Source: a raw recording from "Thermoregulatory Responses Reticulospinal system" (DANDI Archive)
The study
The authors image hindbrain and midbrain neurons in head-fixed, tail-free larval zebrafish warmed by a laser along a random, slowly varying temperature wave. They ask how these neurons encode temperature and swimming. Reticulospinal neurons, which carry motor commands from brain to spinal cord, were backfilled with Texas Red dextran.

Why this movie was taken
It is one plane (16 of 30, 4 µm steps) from one of several fish, not chosen for its content. The larva is 6 days old, mitfa -/-; elavl3:H2B-GCaMP6s +/-. It is a two-photon horizontal section, tail end up, possibly mirrored. Left: green is nuclear GCaMP6s, brightening slowly with neuronal calcium; magenta is a still mean of the red channel (backfilled cells and axons plus background speckle), so it cannot change. Right: GCaMP6s rise above each pixel's 30th percentile, scaled by photon noise. Each frame averages 7 raw frames (about 2.9 s); 168 frames cover 0 to 490.3 s; pixels 1.04 µm. Temperature rises from about 22 °C to 26 °C in the first 20 s or so, then varies between about 26 and 28.7 °C. Tail movements were detected at 21, 23, 88, 109-114, 286 and 481 s; weak ones may be missed. No motion or bleaching correction was added; flicker is photon noise, and focus drift can change which cells look bright.

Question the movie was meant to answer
Does activity in these neurons vary with temperature or tail movements, and if so, when and where?

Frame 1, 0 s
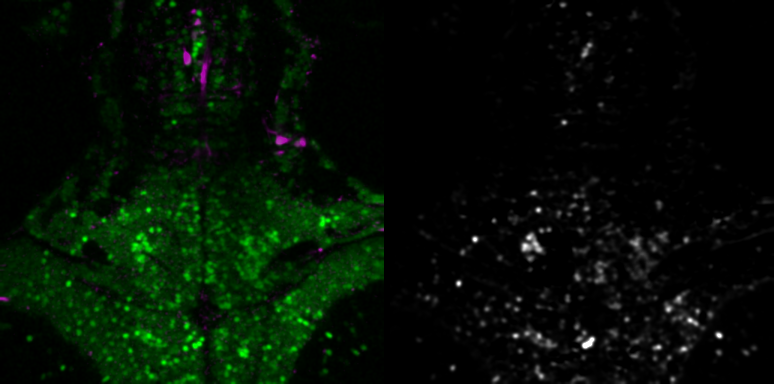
This plane cuts through the brain of a larval zebrafish, from the narrow caudal hindbrain through the broader rostral hindbrain, probably including cerebellum, into the midbrain beyond an oblique cell-poor boundary. Most neurons carry GCaMP6s in their nuclei, so they appear as packed spots while neuropil and ventricle stay dark; the cell-poor margins flanking the midbrain are probably tectal neuropil. Only a few backfilled, presumed reticulospinal neurons lie here, near the caudal midline and as a lateral pair on one side, so this plane samples the descending pathway sparsely.

In other larval zebrafish work, trigeminal neurons relay heat to the hindbrain, where circuits transform it into signals that modulate swimming through reticulospinal output. The experiment asks which neurons follow temperature, its change, or tail movement. Nuclear calcium lags spiking by seconds, so it will blur brief bouts.

The fish is near 22 °C, with no tail movement detected until 21 s. Activity is already uneven: a compact rostral hindbrain cluster on one side, a looser contralateral group and scattered midbrain neurons sit above their own baselines, while the caudal hindbrain is mostly quiet. These may be cool-state or spontaneous activity, or a response to scan onset; early focus or bleaching could contribute, so one frame cannot decide.

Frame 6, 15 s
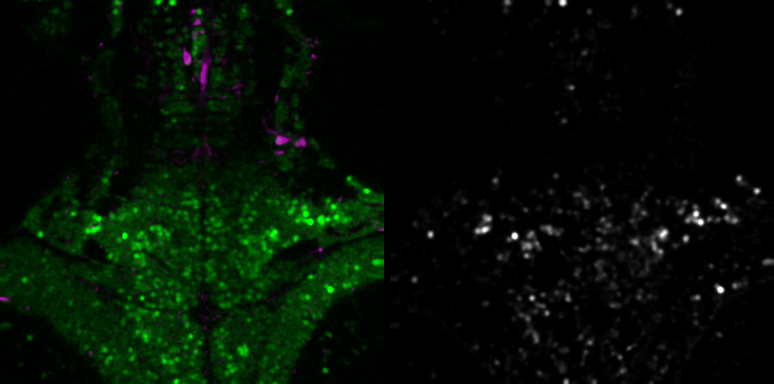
Lateral neurons of the rostral hindbrain, possibly including cerebellum, are recruited on both sides while the fish warms toward 26 °C. By 9 s a small group beside the cell-poor boundary on one side and a string of nuclei in the opposite lateral wing rise above baseline; more join by 15 s, as do a few cells at the caudal edge of the plane. Nuclear GCaMP6s accumulates slowly, so firing probably began seconds earlier. No tail movement is detected until 21 s, so the rise fits heat drive, perhaps relayed from trigeminal neurons, better than motor feedback. It cannot yet separate warmth from warming rate, or exclude pre-movement activity.

Many midbrain neurons active at the start fade mostly by 6 s, and the compact hindbrain cluster dims but persists. That could be cool-preferring cells switching off or adaptation to scan onset; focus drift with heating could add to it. The opposite changes in neighbouring regions argue against uniform bleaching alone.

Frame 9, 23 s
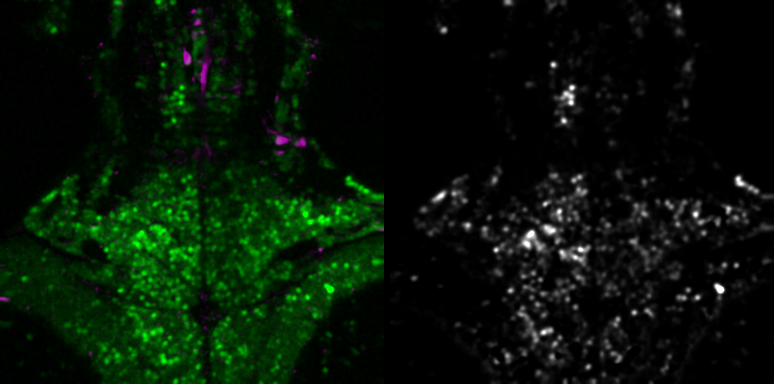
The larva's brain shifts from scattered warming-related activity to a broad, lopsided burst around the first tail movements (21 and 23 s). A compact caudal hindbrain cluster beside the midline, near the medial backfilled neuron, shows a few active nuclei at 21 s and many at 23 s. Rostral hindbrain neurons on that same side rise much more than their partners, with a sharp edge at the midline, while midbrain neurons and both lateral hindbrain margins also rise.

This fits swim command, premotor or movement-feedback activity; the one-sidedness may reflect a turn, as hindbrain turning circuits in other larval zebrafish work are lateralised. Arrival at 26 °C is a competing cause. A movement-induced tilt could mimic some of it, especially at the margins.

Several of the lateral neurons recruited earlier fade by 21 s, before this burst, so they may track warming rate or adapt rather than encode swimming. A small midbrain group on one side peaks at 21 s and then dims, too close to the movement to call a trigger.

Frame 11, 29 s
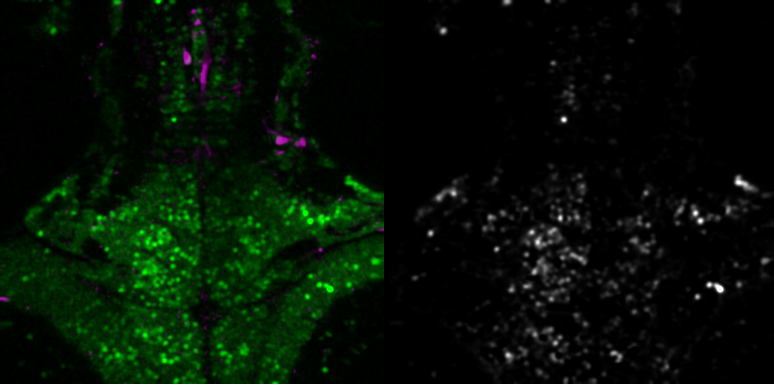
The burst is winding down, at different rates in different groups. The caudal hindbrain cluster beside the midline dims at 26 s and is nearly gone by 29 s, except for one nucleus at its rostral end that stays bright. No tail movement is detected after 23 s while the fish stays warm, so this transient fits swim-related firing better than a response to sustained warmth. A response to warming rate remains possible. The fall over about 6 s is plausible for nuclear calcium clearing after firing stops, while the persistent neuron probably keeps firing.

Rostral hindbrain neurons on the same side decline more slowly and still outshine their partners, so the asymmetry outlasts the movement. This could be persistent firing or a turn-related state, though slow indicator decay contributes. Neurons in both lateral wings and a few beside the cell-poor boundary also remain high, making them better candidates for warmth. The caudal lateral margins fade with the cluster, so tissue settling after movement could explain part of their change.

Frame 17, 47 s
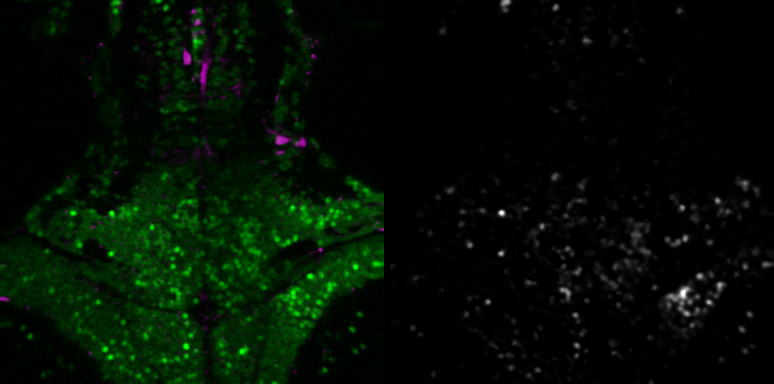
The movement-associated hindbrain activity runs down over about 12 s after 29 s, while the fish stays near 26.5 °C and no tail movement is detected. The favoured rostral hindbrain side falls most, to well under half of its 29 s level, whereas its partner dips by 38 s and partly recovers, so most of the side bias is gone by 47 s. Both lateral margins also dim, which weakens sustained warmth as their drive, although a few wing neurons stay high or brighten. The caudal nucleus I suggested was still firing fades by about 41 s, so prolonged firing or slow calcium clearance suffices.

Midbrain neurons now fire in local groups on the side opposite the favoured hindbrain. A loose lateral group is active from about 32 to 44 s; between 44 and 47 s it dims as a compact group roughly 40 µm more medial switches on beside the cell-poor boundary. These are probably tectal neurons: in other larvae, spatially compact tectal assemblies fire without sensory stimulation [PMC6021757]. With no detected movement and almost steady temperature, motor feedback or a thermal trigger is unlikely. Visual input remains possible, but such a confined, one-sided onset argues against focus drift.

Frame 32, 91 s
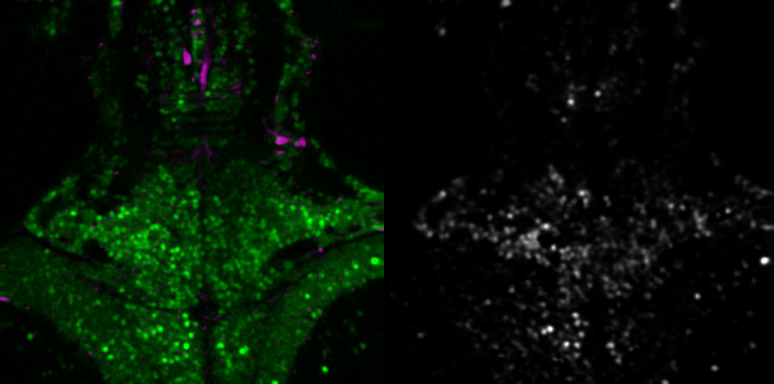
The hindbrain responds again around a tail movement: by 91 s, about 3 s after the one at 88 s, rostral hindbrain neurons rise by similar amounts on both sides. The side favoured at 23 s ends higher because it was already active. Its lateral margin and neurons near the midbrain midline also rise. The fish is near 28 °C and no longer warming, so this recurrence weakens warming as the cause and favours swim command or feedback, though movement-induced tilt may add to it. The caudal hindbrain adds only a few nuclei, now flanking the midline, probably because this movement was weaker or different.

Some activity precedes the movement. At 56–58 s, as the fish rewarms from about 26.1 to 26.9 °C, a few neurons in the wing opposite the favoured side brighten again; they had also risen at 9–15 s, so they are good candidates for warming. A rostral hindbrain group on the favoured side is active from about 62 s, and a few caudal nuclei brighten by 62–82 s, while temperature climbs to 28 °C. Warmth or slowly building swim drive could explain these.

The midbrain assembly fades by 62 s, fires again from the same territory at 65–68 s and is quiet from about 73 s, well before the movement, consistent with spontaneous tectal activity rather than a swim trigger.

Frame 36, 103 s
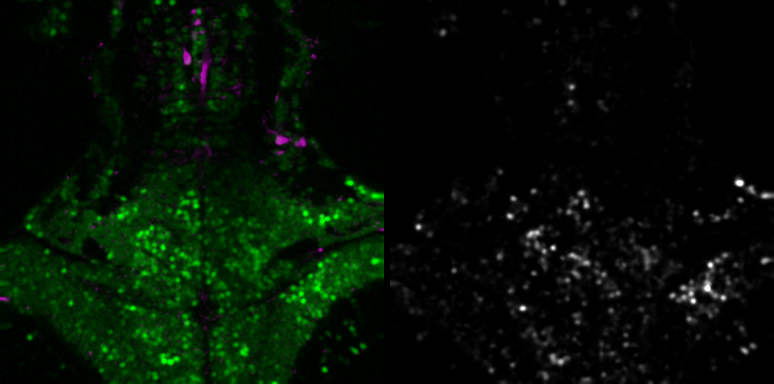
The swim-associated activity decays over roughly 10 s, as it did after the first movements. The favoured side's lateral margin and the midbrain neurons near the midline fade most by 100 s, while medial rostral hindbrain neurons on both sides and a caudal nucleus beside the midline stay active longer. Slow nuclear calcium clearance could explain part of this, but the unequal decay suggests that some neurons kept firing.

Between 100 and 103 s, a compact midbrain group beside the cell-poor boundary switches on, opposite the favoured hindbrain side, where the 47 s assembly lay. This recurrence suggests a locally coupled tectal assembly, though the same cells cannot be confirmed. It precedes the detected movements at 109–114 s, but the 47 s event had no prompt swim, so a trigger role is unproven. Neurons in that side's lateral wing brighten from about 94 s, perhaps with temperature or swim preparation. Nuclear patterns also change elsewhere at 103 s, so a small tilt or undetected movement may exaggerate the onset.

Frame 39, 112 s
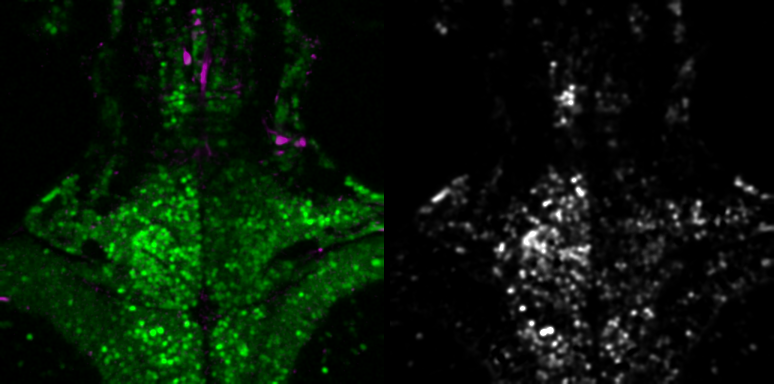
The larva enters a third swim-associated state, and this time the hindbrain builds up in two stages. A compact group within the favoured rostral side strengthens by 106 s, and that side grows by 109 s as movement begins, ending sharply at the midline. Because nuclear calcium lags firing, this side was probably active before the detected swims, which suggests a building motor drive. The fish also warms over these seconds, from about 26.9 to 28.0 °C, and some lateral hindbrain neurons that rose during the initial warming rise again by 107 s, so thermal drive is a real competitor; a missed weak movement is another.

The caudal cluster beside the midline holds only a few active nuclei until 109 s, then more than doubles by 112 s along with the favoured lateral margin and medial midbrain. It responds strongly here and at 21–23 s but weakly at 88 s, so it may follow swim vigour or direction, as command or feedback. Its jump coincides with the movements rather than with the start of warming, which favours a motor link. Abrupt changes at the lateral margins may include movement-induced tilt.

The tectal assembly fades from 106 s and is largely gone by 112 s, so it does not sustain the swim-associated activity.

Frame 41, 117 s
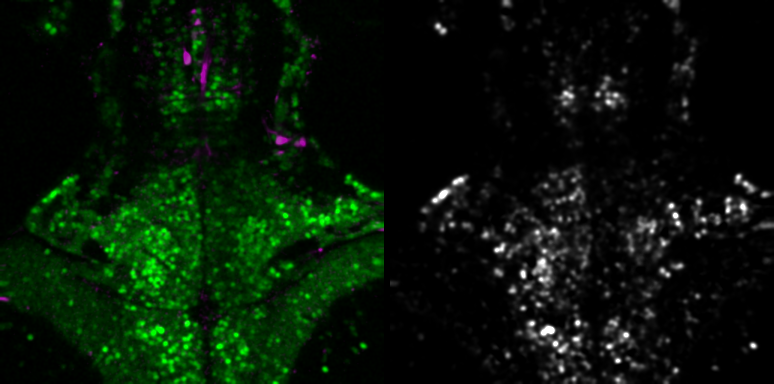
The hindbrain's one-sided swim-associated state is giving way to a more balanced one, with activity recruited on the opposite side as tail movement ends at 114 s. The caudal cluster beside the midline holds its level through 115 s and loses about 40% by 117 s; its mirror-image partner, weak at 112 s, rises nearly threefold by 115 s and stays high, so the two are about equal by 117 s. This is late recruitment of the second side more than a clean exchange. Rostral hindbrain neurons on the favoured side fade from the midline outward, leaving a group nearer the midbrain bright, while a lateral group across the midline rises. The different onset times of the paired caudal clusters fit side-specific command or feedback better than swim vigour alone, perhaps because the fish bent its tail the other way late in this episode. In other larvae, the most strongly direction-tuned hindbrain neurons follow turns toward their own side [PMC4841782], but tail direction is unknown here.

Both lateral margins and the medial midbrain stay active, so the response has not simply ended. A movement-induced roll could exaggerate the left–right difference, though the persistently bright margins on both sides argue against it as the full cause.

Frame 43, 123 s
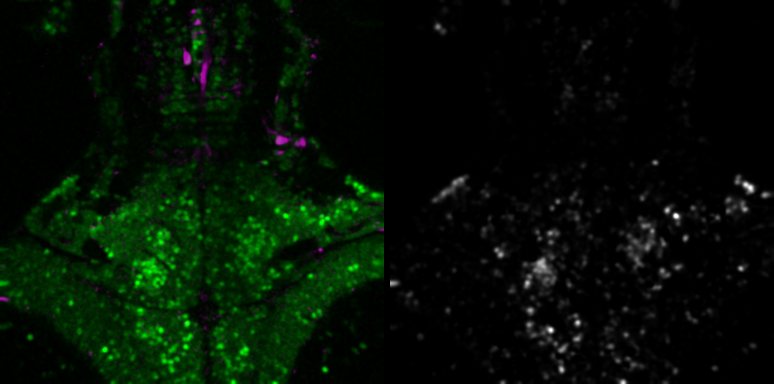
The swim-associated state collapses within about 6 s of 117 s, with no tail movement detected after 114 s. Both caudal clusters beside the midline fade together and are nearly at baseline by 123 s, so the late-recruited side does not outlast its partner. Its recruitment was therefore brief, fitting side-specific command or feedback that stops with swimming. The caudal lateral margins and much of the medial midbrain fall too.

Rostral hindbrain neurons separate into fast and slow groups. On the favoured side the broad medial and caudal population fades, while a compact group nearer the midbrain dims less; the lateral group across the midline also persists, leaving the two sides nearly balanced. Uniform calcium clearance or a focus shift would not readily spare these groups, so their neurons probably keep firing, perhaps holding a slower motor or thermal state. Groups in similar positions were active at 22 °C, which argues against a simple warmth signal.

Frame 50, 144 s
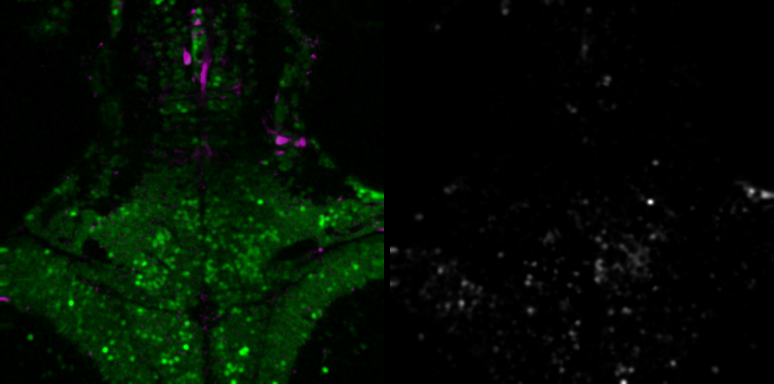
The hindbrain settles into a quieter state whose bias has switched sides, although no tail movement is detected. The slow compact group on the favoured side fades to near baseline by about 138 s, so its persistence after swimming was limited. The lateral group across the midline dims less, and a small medial cluster on that side emerges by 135–138 s and holds. One nearby nucleus brightens by 132 s and stays bright to 144 s. Selective recruitment during general decline suggests continued firing rather than slow calcium clearance, perhaps reflecting a slow motor state. Temperature stays between 27.5 and 28 °C, so a thermal step cannot explain the switch.

At 126–129 s a handful of lateral midbrain neurons opposite the favoured side switch on beside the boundary, tens of micrometres lateral to the 47, 65–68 and 103 s assemblies, whose territory stays quiet; they fade by 135 s. This event also brings no detected swim. By 144 s a looser midbrain group on the favoured side rises; spontaneous tectal firing is plausible, but this faint group could include drift. The lateral margins also diverge, one fading while the other stays bright, so a slight roll may contribute to the asymmetry.

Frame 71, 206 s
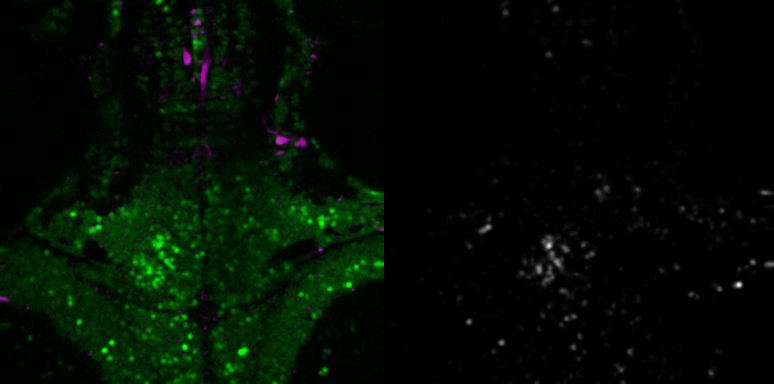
The rostral hindbrain shifts its bias back to the originally favoured side, with no tail movement detected since 114 s. The opposite side is still diffusely active at 153 s. By 164 s both sides are active as the fish rewarms from about 26.7 to 27.8 °C, and by 176 s both are subdued. The compact group then strengthens from 185 to 206 s, across a cool trough near 26.3 °C and the rewarming after it, while the medial rostral hindbrain opposite stays dark, so warmth alone does not set it. The caudal hindbrain stays mostly quiet, so this bias does not require detected swimming. In other larvae, a hindbrain circuit alternates between sides and biases turns [PMC4841782]; these cells may belong to it, but the bilateral phase and lull do not show clean alternation.

Midbrain neurons fire on both sides. On the favoured hindbrain side a loose lateral assembly is active at 159–170 s and again at 182–185 s; opposite, a dense group appears by 191 s, about 40 µm lateral to the 47 s assembly, and is mostly gone by 206 s. None brings a detected swim. Two adjacent nuclei in the favoured side's lateral wing peak at 167 and 194 s, both during rewarming, and had also risen at 9–15 s, so they are probably warming-responsive. Such confined onsets fit local firing better than focus drift.

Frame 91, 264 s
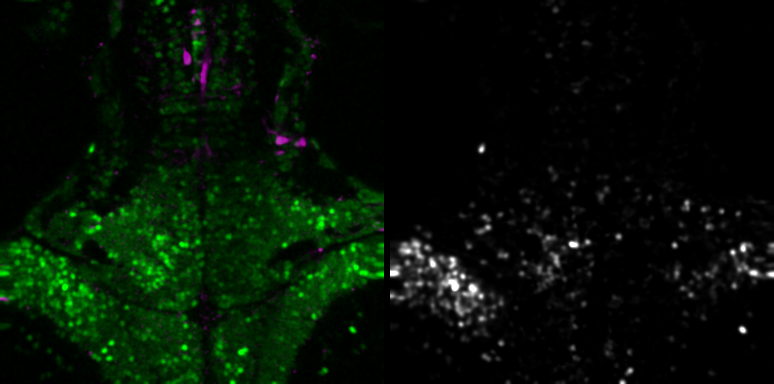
Midbrain neurons fire in brief, mostly one-sided assemblies while the hindbrain's swim-associated state stays off. By 214 s an assembly lights up in the lateral midbrain on the favoured hindbrain side. By 223 s it has faded and a dense one is active opposite, at the 47 s site; this spreads laterally by 229 s and has mostly dimmed by 235 s. A smaller assembly then fires on the favoured side at 250 s and fades by 258 s, before a larger group there, the biggest yet, fires by 264 s with fewer lateral neurons opposite. The alternating sides and confined onsets fit spontaneous tectal firing, though the bilateral event could reflect shared visual or thermal input.

The fish cools from about 28.1 to 26.5 °C between 238 and 256 s, and a few scattered neurons in the favoured side's lateral wing and the midbrain peak near 250 s, so these may signal cooling. The favoured side's compact rostral hindbrain group wanes by 244 s, returns by 255 s near the cool trough and is more scattered by 264 s; with no tail movement detected, a slow internal rhythm explains this better than warmth. One lateral caudal hindbrain nucleus brightens from 223 s and stays bright, suggesting sustained firing. The caudal midline clusters remain largely quiet, which supports their link to swimming.

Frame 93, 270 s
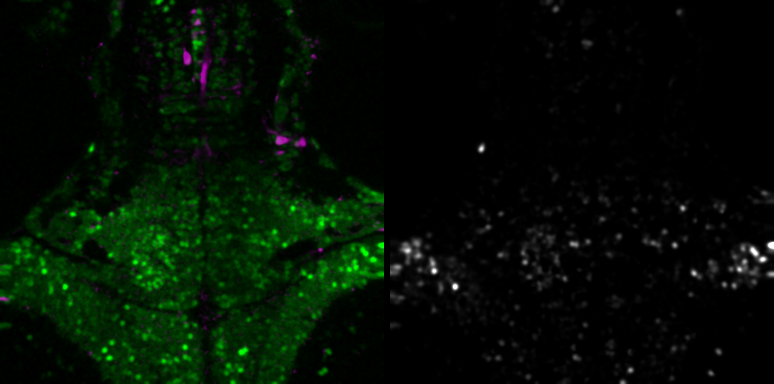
The large midbrain assembly on the favoured hindbrain side shuts down within about 6 s, while lateral midbrain neurons opposite become more active. The assembly's medial part falls almost to baseline by 270 s, but a lateral subset and two bright nuclei persist. Across the brain, the smaller lateral group strengthens by 267 s and stays bright. The two sides therefore peak at different times, so a shared visual or thermal input would have to reach them unequally; separate, probably spontaneous tectal assemblies fit better. A roll could produce opposite changes, but the steady lateral caudal nucleus and the uneven fade within one assembly argue against it as the full cause.

The fast loss also shows that nuclear calcium can clear within about 6 s here, which supports continued firing where hindbrain groups stayed active longer, unless those cells clear it more slowly.

The favoured side's compact rostral hindbrain group dims but remains recognisable. The caudal midline clusters stay quiet, and no tail movement is detected, so this midbrain exchange has no detected motor output.

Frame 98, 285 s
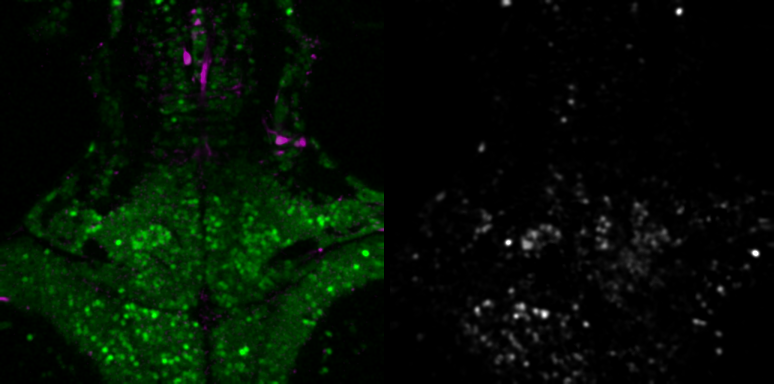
Neurons on both sides of the rostral hindbrain build up activity before the 286 s tail movement, while the lateral midbrain assemblies shut down. By 276 s the compact group on the favoured side tightens and brightens, and medial and lateral groups opposite rise, becoming broadly active by 282 s. As at 106–109 s, firing therefore precedes the detected movement, which fits growing motor drive. It also accompanies warming, from about 26.7 °C at 262 s to 28.6 °C at 286 s, and lateral wing neurons on the favoured side that rose at 9–15 s rise again by 270–276 s, so part of the buildup is probably thermal. Unlike the earlier one-sided swims, this buildup is bilateral.

Midbrain neurons on the favoured side join by 279 s and form a dense, more medial group by 282 s. It precedes the movement but could be another spontaneous assembly. The older lateral assemblies fade on both sides, except for a bright nucleus opposite.

Only a few caudal nuclei beside the midline brighten, from about 279 s. The 285 s frame probably overlaps the movement, so nuclear calcium may not yet show the full response. The lateral caudal nucleus finally dims, without following the buildup.

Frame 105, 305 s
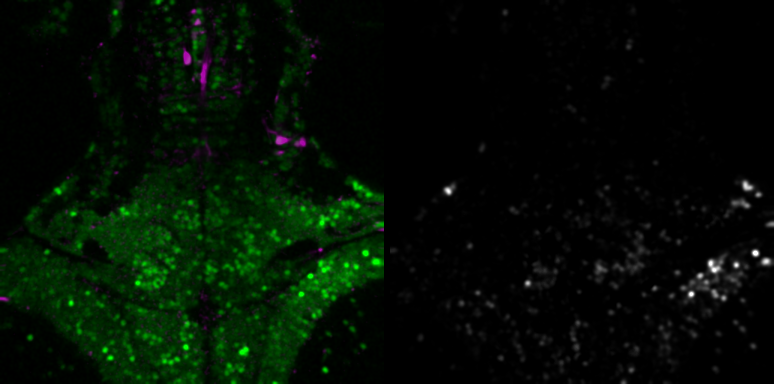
The larva's bilateral buildup becomes a brief swim-associated burst. By 288 s, about 2 s after movement, rostral hindbrain and both lateral margins are broadly active. The caudal cluster beside the midline joins only now, mainly opposite the favoured side, with a weaker partner. This supports side-specific command or feedback, perhaps a bend the other way, and separates late caudal firing from rostral activity that precedes movement.

The caudal cluster dims by 291 s and is nearly gone by 294 s. Rostral activity narrows to a favoured-side group near the midbrain and looser neurons opposite, both weak by 302 s. The medial midbrain group also fades.

A few nuclei in the lateral wing opposite the favoured side peak around 299–302 s, after the burst, so they may follow temperature or a slow post-swim state; a small tilt could contribute. At 305 s a dense lateral midbrain assembly switches on beside the boundary on that side, without detected movement, again fitting spontaneous tectal firing.

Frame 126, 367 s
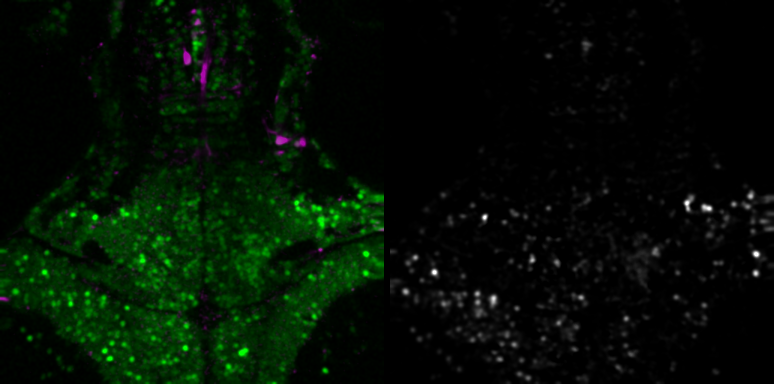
Midbrain neurons keep firing in shifting local assemblies while the swim-associated hindbrain state stays off. The assembly opposite the favoured hindbrain side mostly shuts down by 317 s, when a compact group farther lateral is bright; at 320 s a lateral assembly also fires on the favoured side. Part of the original territory is active again at 326 s, and by 346–352 s a more medial set leads, with a few nuclei also active across the brain. These changing memberships suggest overlapping, probably tectal, ensembles rather than one fixed assembly. By 367 s activity is widespread in the favoured side's midbrain and has largely faded opposite.

Neurons in the wing opposite the favoured side, active in changing subsets since 326 s, brighten strongly by 367 s, as the fish cools from about 28.1 °C at 352 s to 26.4 °C near 370 s. Several scattered neurons that peaked during the cooling near 250 s peak again, so at least part of this activity probably reports cooling rather than warmth. However, streaked nuclei at the wing's edge suggest tissue motion, and the neighbouring rostral hindbrain has turned from discrete nuclei into a diffuse haze since 346 s, so a focus shift may contribute. The caudal midline clusters stay nearly quiet; a few weak nuclei at 367 s could reflect the same motion or a missed weak swim.

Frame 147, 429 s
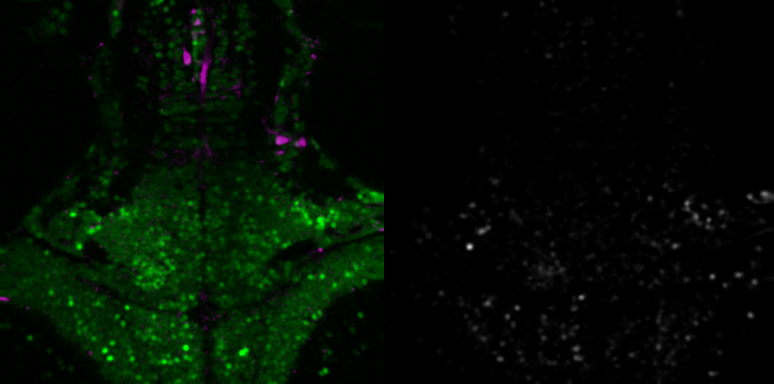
The favoured side's compact rostral hindbrain group switches on again without a detected swim. It is weak at 388 s, gathers from 399 s, peaks between about 408 and 420 s and is fading by 429 s. It stays high while temperature slips from 27.9 to 27.1 °C, so warmth does not drive it directly; a slow internal state, perhaps turn bias, fits better. Its earlier rises before the 109 and 286 s movements therefore need not command swimming. Only a few weak caudal nuclei near the midline brighten at 399–408 s, so the caudal clusters remain more closely tied to movement.

Some scattered neurons follow temperature change. Nuclei in the favoured side's lateral wing that rose during earlier warming brighten at 373–379 s as the fish rewarms, and a few that peaked during cooling near 250 and 367 s fire again at 408–411 s as it cools.

Lateral midbrain neurons fire in turn on the two sides. The widespread activity on the favoured side contracts laterally by 376 s, becomes a dense assembly at 388–391 s and mostly ends by 399 s. A lateral assembly appears opposite at 408 s and fades by 414 s; a different, more medial one fires there at 420–423 s. This again fits local, probably tectal, ensembles. The opposite hindbrain's haze clears by 388 s, while streaked shapes at that wing's edge still suggest tissue motion.

